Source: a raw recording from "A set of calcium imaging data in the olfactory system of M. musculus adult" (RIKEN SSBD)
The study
The authors use in vivo two-photon GCaMP imaging at several levels of the adult mouse olfactory system (sensory neurons, their axon terminals in glomeruli, and mitral/tufted cells) to compare activity during nasal airflow and during odors.

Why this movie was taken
It is one of a series of short scans of the dorsal olfactory bulb in an anesthetized mouse, recording ongoing activity. The indicator is GCaMP3 (brighter when calcium rises) in mitral/tufted cell dendrites in glomeruli. No odor is listed; sniff or airflow times are unknown. Both panels show the same 509 x 56 µm strip (about 0.66 µm per displayed pixel). Top: gray fluorescence, fixed contrast, lightly smoothed. Bottom: dF/F against the mean of the whole movie, 5 µm blur: black no change, red +12%, yellow +32%, white +60% or more, blue -10%, cyan -20%. There are 120 frames, 0.061 s apart, 0.0 to 7.3 s. The reference is the movie mean, not a quiet baseline, so blue means below average. Detector offset is not subtracted, and motion and bleaching are not corrected. Individual glomeruli are not labelled.

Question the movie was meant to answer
Without a listed odor, does calcium in mitral/tufted dendrites change over time, and if so where, when, and with what timing across the strip?

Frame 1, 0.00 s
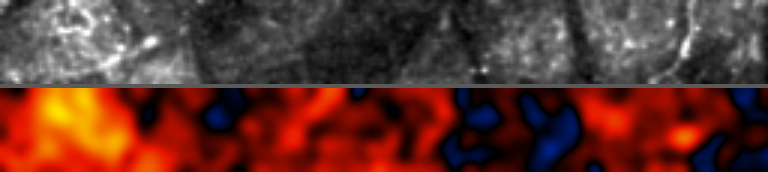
The strip crosses several glomeruli of the dorsal olfactory bulb, where mitral and tufted cells spread apical dendritic tufts to receive glutamate from sensory axons. In general, each glomerulus collects axons expressing one odorant receptor, so its sister cells share input, while periglomerular and short-axon cells adjust its gain. Even without odor, inhaled air can drive sensory neurons, some of which are mechanosensitive to a degree set by their receptor [PMC13116878], and mitral/tufted cells also fire spontaneously. Synaptic input and back-propagating spikes let calcium into the tufts, where GCaMP3 reports it, smoothed over a few hundred milliseconds. The scan asks whether this ongoing activity is rhythmic, and whether glomeruli share its timing.

At the start the network is probably already active, and unevenly so. The glomerulus near one end, with bright looping dendrites, holds calcium about 20% above its movie average across its neuropil and close to 30% in its core, which suggests its sister tufts are loaded together. The dimmer middle territory is raised about 6%, while a granular glomerulus farther along sits at its average. Its neighbour, bordered by a thick bright process that is probably a dendrite, is raised about 7% almost throughout. Other scans of this series also begin about 5% high over the whole field, so bleaching or settling could explain the small elevations, but not easily the looping-dendrite excess or the differences between glomeruli. One frame cannot show whether calcium is rising or falling.

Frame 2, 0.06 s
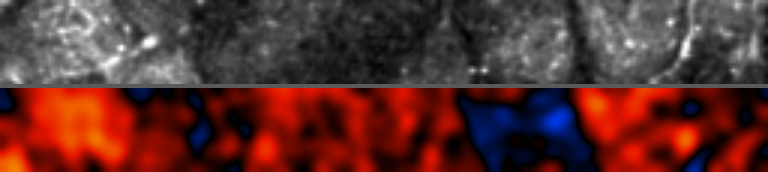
The glomeruli keep their separate calcium levels over this 61 ms step, which supports the view that each set of sister tufts follows its own recent input. The glomerulus with looping dendrites is still loaded across its neuropil but has dropped from about 20% to about 13% above average. Because the whole neuropil falls together, this is more than photon flicker, and could be calcium clearance and GCaMP3 decay after an earlier burst; a focus change or early bleaching could add to it.

The granular glomerulus is now just below its average over most of its width, by only a percent or so, while its neighbour across the dark gap rises slightly to about 9% above. Opposite small changes on two sides of a narrow gap fit separate receptor inputs better than bleaching or a shared brightness change. Whether the granular tufts are inhibited or simply between bouts of input cannot be told yet.

In the dim middle territory the raised patches rearrange faster than GCaMP3 normally decays, so they are probably photon noise; only the overall elevation of about 5% is credible. The raised spot beside the thick process persists near 18–19%, so it may be real local dendritic calcium.

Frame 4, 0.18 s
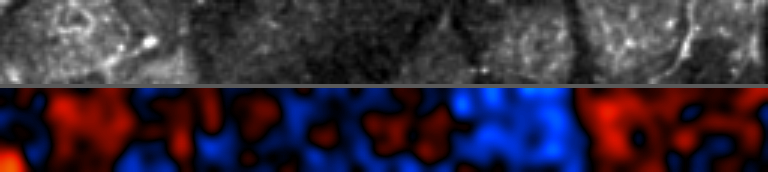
Calcium is probably falling in tufts across the strip, as expected when mitral and tufted cells come off a shared bout of excitation. Over two steps the glomerulus with looping dendrites drops from about 13% to 3% above average, and the granular glomerulus sinks from about its average to 7% below, with all of its neuropil depressed. Its neighbour across the dark gap declines least, from about 9% to 5% above, so the glomeruli keep different levels while moving in the same direction. A common drive such as airflow could end for all of them together, with local input or periglomerular inhibition setting each one's level, but neither is measured here.

The middle territory behaves differently in time: it stays near 5% above average for one more step, then falls to about average in the last 61 ms. That delay suggests its tufts come off the bout slightly later than those in the looping and granular glomeruli. The last drop is quick for GCaMP3, whose signal halves in about 190 ms in cortical dendrites [PMC3465963], so a small axial movement could add to it. The tissue does not shift sideways by more than a fraction of a micrometre.

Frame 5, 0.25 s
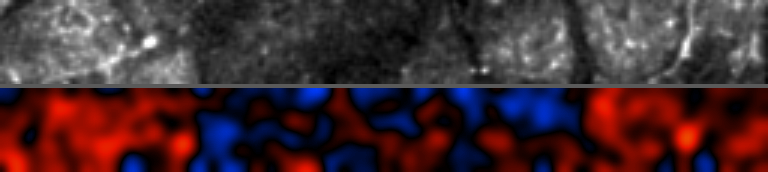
The fall has stopped, and tufts in the looping-dendrite glomerulus and the granular one brighten together, as a new round of shared excitation would produce. The glomerulus with looping dendrites goes from patchy to raised almost throughout, from about 3% to 7% above average. The granular glomerulus recovers from about 7% below average to near it, with its deficit now confined to one side. Its neighbour across the dark gap holds at about 5% above, gaining only near the thick process. The dim middle territory remains a noisy mix around its average, so the brightening is not uniform.

Calcium entry can lift GCaMP3 this quickly, so a fresh volley of sensory input or mitral/tufted spikes is plausible. The tissue stays in register to within about 0.2 µm, so sideways motion does not explain it; a change in focal depth cannot be excluded, but it would not naturally spare the middle territory. The quick reversal suggests that the preceding fall was the gap between two bouts rather than a lasting decline.

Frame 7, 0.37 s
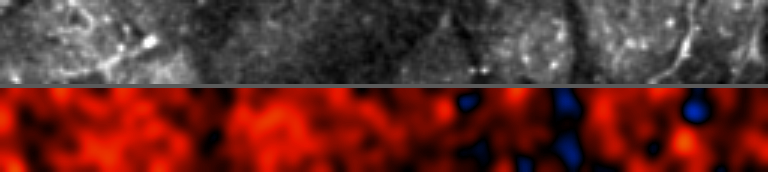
Mitral/tufted dendrites in the dim middle territory are now probably taking up calcium, joining the shared excitation after the looping and granular glomeruli. The middle neuropil climbs over two successive steps, from about average to about 3% and then 8% above, most strongly in the part nearer the looping dendrites. That continuous, broad rise is harder to explain by photon noise than its earlier flicker. The glomerulus with looping dendrites reached about 10% one step earlier and has begun to slip back, and the granular one peaked then too, about 4% above average. The middle tufts therefore crest about one step, some 60 ms, after the other two.

This staggered order could reflect different input latencies, a different mix of mitral and tufted dendrites, or local inhibition within one airflow-driven bout, but none is measured. A single focus shift would be expected to change all territories at the same moment, so the delay argues for calcium.

On the thick process, one stretch remains about 16% above average while the adjoining stretch is slightly below. The tissue has not moved sideways enough to create this pair, so local dendritic calcium there remains possible.

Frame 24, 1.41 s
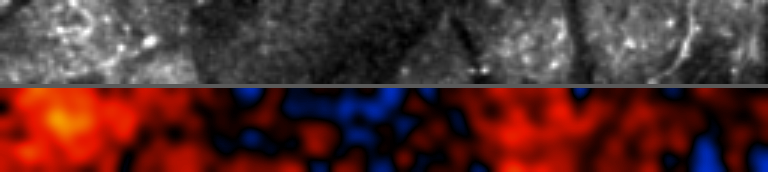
The glomeruli are excited in a regular rhythm, and the looping-dendrite and granular tufts keep step with each other. Since 0.37 s both have crested at about 0.68, 1.06 and 1.41 s, roughly one bout every 0.36 s. The crests are growing: the looping-dendrite neuropil reaches about 7, 10 and 13% above average, and the granular neuropil about 2, 4 and 8%. Synchronous sensory input or mitral/tufted firing could load both, with tuft excitability or periglomerular inhibition setting each swing. The spacing fits breathing, which runs at 2–4 Hz in anesthetized rodents [PMC7378796], but breathing was not recorded.

The middle territory follows rather than joins: its crests come at about 0.77 and 1.11 s, some 50–90 ms after the other two, as at the first bout. At 1.41 s it is again only around average while they peak.

The neighbour across the dark gap keeps less regular time, sinking to about 4% below average near 0.6 s and returning to about 5% above by 1.41 s. In the trough at 1.23–1.29 s it stays about 2% above while the granular glomerulus is 6–7% below, and at the crest their ranking reverses.

Some steps are fast for GCaMP3, so axial tissue movement could add to the swings; sideways movement is negligible, and one shared focus change would not give a delayed middle territory.

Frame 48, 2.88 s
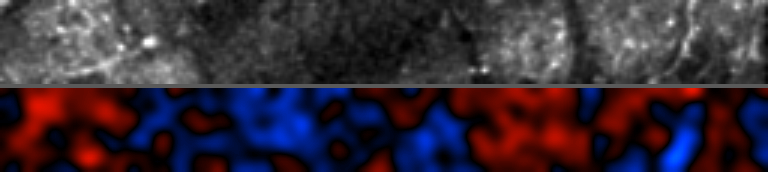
The rhythm continues, and each glomerulus sets its own size of response to a drive they time alike. The looping-dendrite and granular tufts crest together again near 1.79, 2.14, 2.5 and 2.88 s, usually within about 40 ms of each other. Their amplitudes diverge: the looping-dendrite crests shrink from about 10% to 4–6% above average, while the granular crests are about 7 and 9%, then barely reach average at 2.5 s, then recover to 5%. The granular trough at 2.70–2.76 s, 9–10% below average, therefore follows a bout that largely failed there, through weaker input or stronger local inhibition, rather than an earlier fall.

The middle territory still crests later, by about 45–90 ms at the three paired bouts (1.85, 2.20 and 2.58 s), and is again below average at 2.88 s while the others peak. A delay repeated this often favours a stable latency or cell-type difference over chance.

The neighbour across the dark gap is about 5% above average at 2.58–2.64 s, when the granular tufts are already 5–6% below, and it falls only to about average by 2.82 s. These opposite moves on two sides of a narrow gap argue for partly independent calcium.

The shrinking looping-dendrite crests could reflect weaker drive, inhibition or bleaching. Axial movement could inflate individual swings, but no sideways shift accompanies them.

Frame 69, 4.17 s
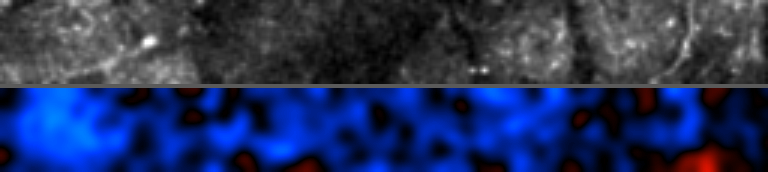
The looping-dendrite tufts have probably shifted to a lower calcium state, as if their sensory drive had weakened or local inhibition had grown. They still join the bouts near 3.23 and 3.60 s, but only to about 2–3% above average, and fail to show a clear crest near 3.98 s. From 3.80 s they stay 6–10% below average, reaching their lowest at 4.17 s. A deficit lasting this long is well within GCaMP3 kinetics. Bleaching may contribute, but the neighbour across the dark gap climbs to about 5% above average at 3.99–4.05 s, so uniform bleaching alone is insufficient. Local focus drift remains possible, although the loops stay recognisable and in register.

The granular tufts keep the beat, cresting near 3.23, 3.56 and 3.98 s, but from progressively lower levels: about 6%, 3% and then just average, with a trough 9% below at 3.80–3.86 s. The middle territory crests at about 3.26, 3.66 and 3.99 s. Its delay thus ranges from barely measurable to about 100 ms, but it still does not lead, so the order holds while the interval varies from cycle to cycle.

The neighbour's drop from about 2% above to 2% below average in the last 61 ms is small, and may simply end its slower swell.

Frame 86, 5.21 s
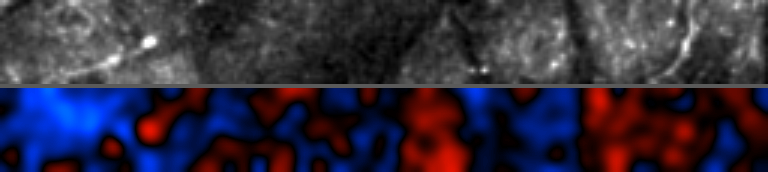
One cell now produces its own calcium event beside the looping-dendrite glomerulus. A compact swelling about 9 µm wide on the bright process, perhaps a small cell body or a dendritic varicosity, leaves its baseline near 4.3 s, climbs to about 25% above average by 4.60 s, holds there until about 4.85 s, and fades to about 10% by 5.21 s. The surrounding neuropil stays near or below average, and the tissue holds its place throughout. A rise over about 0.3 s, a plateau and a slower fall suit a burst of spikes or sustained local calcium entry read by GCaMP3, and make a focus shift unlikely.

The looping-dendrite tufts remain in their lower state. Their crests at 4.27, 4.60 and 4.97 s only reach about average, and they sink to 7% below by 5.21 s. Weaker drive, stronger local inhibition, bleaching or drift could each explain this.

The other territories keep their order. Granular tufts crest with the looping ones, reaching 7–8% above average at 4.60 and 4.97 s. The middle territory follows by about 80–125 ms, up to 4% at 5.06 s, and its edge nearest the granular glomerulus peaks later still, at 5.15 s. The neighbour across the dark gap rises to about 4% by 5.21 s, when granular tufts are again slightly below average. Staggered input or local inhibition could order them.

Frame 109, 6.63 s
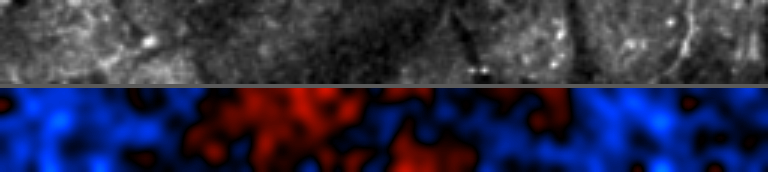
A second local calcium event appears on the bright process just as the first ends. While the swelling fades to baseline by about 5.6 s, a stretch of the same process about 25 µm nearer the looping tufts rises from below average to about 18% above by 5.4 s, holds until about 5.7 s, and is back by about 6.2 s. Part of the dendrite between them never clearly brightens, so this could be two separate local entries, a slow signal passed along the neurite, or two overlapping cells. The delay of nearly 0.8 s is far too long for a back-propagating spike. Nearby tissue stays in place and near its average, which argues against refocusing.

The granular tufts meanwhile give their strongest bouts yet, about 15% above average at 6.07 s and 12% at 6.44 s, after crests of only 1% and 5% at 5.34 and 5.71 s. The looping-dendrite tufts keep the same timing but swing only from about 8% below to 3% above, so they remain in their lower state. The drive to the two is no longer matched in strength, although it is matched in time.

The middle territory again follows each granular crest by about 60–110 ms, reaching 3–5%. The neighbour across the dark gap ends about 6% below average, through weak drive, local inhibition or a slower cycle of its own. The granular fall from 12% to average in about 120 ms is fast for GCaMP3, so axial movement may enlarge it.

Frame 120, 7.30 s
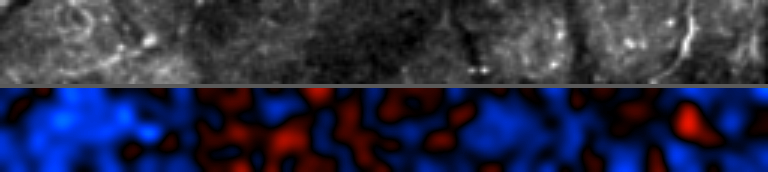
A dendrite in the glomerulus across the dark gap carries what is probably a local calcium transient, while the tufts around it keep rising and falling. A spot on the thick process, below average at 6.63 s, begins to brighten at 6.87 s and reaches about 16% above average, 20% in its core, by 7.12–7.24 s before easing to about 10%. It stays raised through the broad dip at 7.05 s. The adjoining stretch of the same process does not brighten and nothing shifts sideways, so this looks like local calcium entry or one cell's spikes rather than displacement.

The strip also passes through another bout. Granular tufts crest near 6.82 s, about 9% above average, and the middle territory follows about 40–70 ms later, reaching 7%, its strongest response since 0.37 s. Both then decline over about 180 ms to 3% below at 7.05 s, a pace less demanding for GCaMP3 than a single-step fall. A smaller granular crest follows near 7.16 s. The neighbour recovers to about 4% above average at 7.12 s, so its earlier deficit was not lasting.

The looping-dendrite tufts reach only about 4% above average at 6.80 s and end about 7% below. The scan supports ongoing, rhythmic glomerular activity with consistent differences in timing, but without a breathing record its rhythm cannot be firmly assigned to airflow.

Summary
Olfactory sensory axons release glutamate onto mitral/tufted tufts in each glomerulus, and periglomerular cells adjust that drive; GCaMP3 reports the resulting tuft calcium. The tufts were never steady. The looping-dendrite, granular and middle territories shared a rhythm of about 2.8 bouts per second, one every 0.36 s. Looping-dendrite and granular tufts crested together, and the middle tufts followed by about 65–80 ms. The neighbour across the dark gap joined weakly and swelled more slowly. This rate lies within the 2–4 Hz breathing of anesthetized rodents [PMC7378796], but breathing was not recorded.

Response sizes also drifted. The looping-dendrite glomerulus sank from about 20% above average at 0.00 s, and 13% at the 1.41 s crest, to 10% below at 4.17 s, then partly recovered. The granular one gave its largest bouts late, about 15% at 6.07 s and 12% at 6.44 s. Three compact events broke out on single processes: the swelling (about 4.3–5.5 s), another stretch of the same process (5.2–6.1 s), and the thick process (6.87–7.30 s).

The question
Yes, with one reservation. Fluorescence changed throughout without a listed odor, rhythmically and over most of the strip. The timing was ordered: the middle territory crested after its granular or looping-dendrite partner in every paired bout, by about 16–125 ms, although near 3.98 s the delay was barely measurable. Two other scans of the series showed the same 2.8–2.9 Hz rhythm, also with timing that differed between places. The tissue moved sideways by no more than about 0.2 µm, and a single axial movement should not delay one territory between two that crest together, so calcium is the likelier source. Axial motion may still enlarge the fastest swings: GCaMP3 signals halve in about 190 ms in cortical dendrites [PMC3465963], yet granular tufts fell from 12% to average in about 120 ms. Without a breathing record, airflow remains a plausible cause, not a shown one.

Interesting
1. Glomeruli shared a beat but not a phase. In anesthetized mice most glomeruli lock to the sniff, and mitral and tufted cells prefer different phases [PMC7378796]; receptor-specific airflow sensitivity, or more mitral dendrites in the middle territory, could produce its delay. High confidence in the order, low in its cause. Align many breaths to a nasal sensor, then block the nostril.

2. The looping-dendrite glomerulus weakened while the granular one strengthened under the same beat. Bleaching alone would not do this; adaptation of one receptor's input or growing periglomerular inhibition could. Moderate-to-low confidence, because focus may have drifted. Longer scans with a calcium-insensitive red marker, then GABA receptor block, would test this.

3. Single processes carried private events of roughly half a second to a second. Two came in succession on one process, about 25 µm and nearly 0.8 s apart, with part of the stretch between them little changed. These may be separate local calcium entries, a slow dendritic signal or two overlapping cells; moderate confidence that they are calcium, low in how they arise. Image sparsely labelled cells in fast volumes while recording their somatic spikes.

